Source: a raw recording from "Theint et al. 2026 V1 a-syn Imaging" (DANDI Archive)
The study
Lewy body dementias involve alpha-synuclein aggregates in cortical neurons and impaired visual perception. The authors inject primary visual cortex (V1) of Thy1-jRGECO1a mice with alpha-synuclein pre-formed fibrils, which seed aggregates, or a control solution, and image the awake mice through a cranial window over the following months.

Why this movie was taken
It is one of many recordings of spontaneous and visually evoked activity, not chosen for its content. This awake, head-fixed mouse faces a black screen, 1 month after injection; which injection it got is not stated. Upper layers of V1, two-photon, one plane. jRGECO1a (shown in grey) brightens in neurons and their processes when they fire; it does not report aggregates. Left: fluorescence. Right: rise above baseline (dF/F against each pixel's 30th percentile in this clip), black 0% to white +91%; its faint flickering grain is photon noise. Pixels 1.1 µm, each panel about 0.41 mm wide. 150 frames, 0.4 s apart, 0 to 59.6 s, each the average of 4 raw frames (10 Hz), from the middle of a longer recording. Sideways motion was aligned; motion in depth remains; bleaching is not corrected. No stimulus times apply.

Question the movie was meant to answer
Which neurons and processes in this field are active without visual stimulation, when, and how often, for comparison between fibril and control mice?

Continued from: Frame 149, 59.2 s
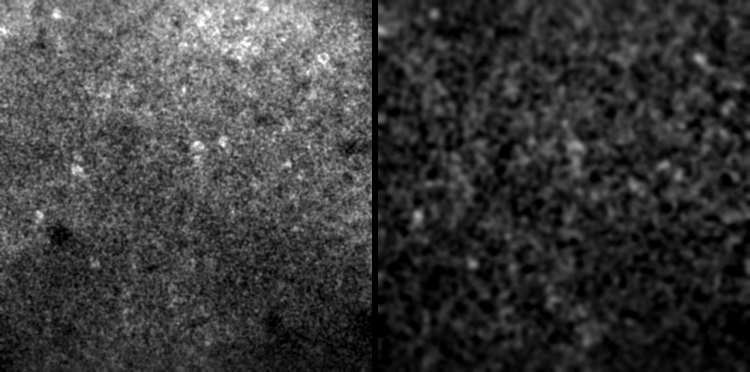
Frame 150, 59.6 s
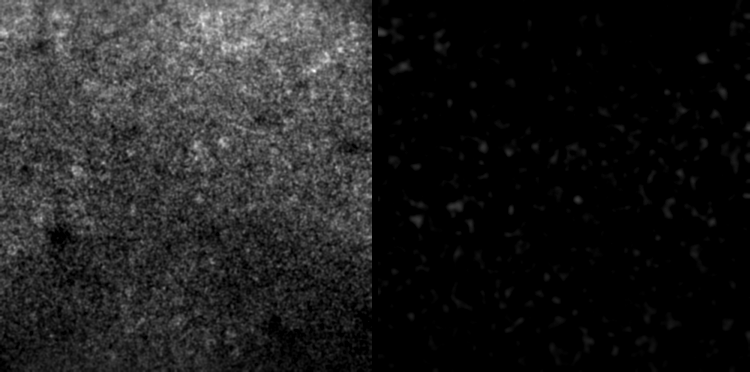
The silence returns as the clip ends: within one 0.4 s frame the neuropil falls from broadly raised to at or below baseline almost everywhere, and no neuron shows strong calcium entry. The resting soma dims with the rest but remains visible. Fine tissue detail is nearly unchanged, so the fall fits the end of a brief input or an overall loss of brightness more than a shift in depth, although a thin, curved process that was not clear at 59.2 s is now visible.

The three cells that rose at 59.2 s all weaken, yet each keeps part of its excess over its surroundings: the mid-field soma, the ring-shaped cell near the edge and the soma near the resting cell. A partial fall is what residual calcium after a few spikes would give, and it supports weak firing at 59.2 s. The streak beside the mid-field soma fades too, so it could belong to that cell, but one frame is too little to show it. A small spot about 58 µm from the mid-field soma is barely raised and is not a clear burst.

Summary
In upper-layer V1, spikes admit calcium through voltage-gated channels and jRGECO1a brightens. In V1 of Thy1-jRGECO1a mice the signal halves within about 0.2 s (PMC6181368), so most frames report nearly current firing. Recurrent, thalamic and arousal-related inputs can drive this without visual stimulation. Here, small groups of scattered neurons fired briefly between lulls, and many of the same cells returned.

Four somata were raised at 0.0 s. One neuron fired a burst from 1.6 to 3.2 s, and cell A and a partner peaked at 4.4 s. Three distant somata were active at 10.4–12.0 s and a denser group at 14–19 s, including one cell raised for about 5 s. The central soma saturated at 22.8 and 48.8–49.2 s. Cells B and C fired together at 26–27 s, A, B and C at 36.0 s, C then A at 53.2–53.6 s, and A again at 58.4 s.

Brightness also changed across the whole field, notably up at 2.4, 34.0, 48.8 and 57.2 s and down at 8.8, 52.0, 56.4 and 58.8 s. Resting structures changed roughly in proportion and usually stayed sharp, so these events could be shared input, an overall brightness change, or both. Movement in depth is best supported at 5.2–5.6 s.

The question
The movie answers this largely for somata. Of 103 candidate positions, 64 rose clearly above their surroundings at least once in the minute, 36 at least twice and 24 three times or more, against 2 of 200 random positions rising once. Cell A had about eight episodes (0.0, 4.4, 28.0, 35.2–38.0, 43.6, 48.0, 53.2–54.0 and 58.4 s), cell C about seven and cell B about four, mostly between 26 and 38 s. The central soma fired in several bouts, strongest at 22.8 and 48.8 s.

These counts are estimates: weak events are missed, edges are poorly sampled, and slow or brief depth changes can hide or reveal a cell. Processes are less certain, because neuropil cannot be separated from field-wide brightness. With the injection unstated and one mouse, the clip cannot compare fibril with control animals. In somatosensory cortex nine months after striatal fibrils, others found more spontaneous activity and synchrony (PMC8643497), but that cannot be read into this mouse.

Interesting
1. Distant cells fired together repeatedly. Cells A and C, about 315 µm apart, correlate at 0.43, and B and C, about 325 µm apart, at 0.65, above every time-shifted control (at most 0.23 and 0.34). They may share long-range or arousal-related input; a recurring depth position could mimic this. Confidence is moderate. Longer, depth-corrected recordings with pupil and running records, then paired stimulation, could test it.

2. The long-visible soma was not constant: its excess brightness was low at about 7–25 s and nearly twofold higher after 33 s, with dF/F up to about 60% at 49.2 s. It may have entered a state of frequent firing or raised calcium, or a slow depth drift may have centred it. Indicator stored in lysosomes, known in these lines (PMC6181368), could explain a bright resting level but not the change. Confidence is moderate; a calcium-insensitive marker would help.

3. The field flickered between about 19% below and 17% above its mean, with almost no memory from one 0.4 s frame to the next. Another recording of this mouse behaved alike, whereas two other mice changed less and more slowly. Neuropil in V1 is known to be highly coherent over at least 200 µm (PMC5519560), but drops below baseline shared by resting structures suggest that brightness itself also varied. Which dominates is unknown. A second, calcium-insensitive channel would decide.

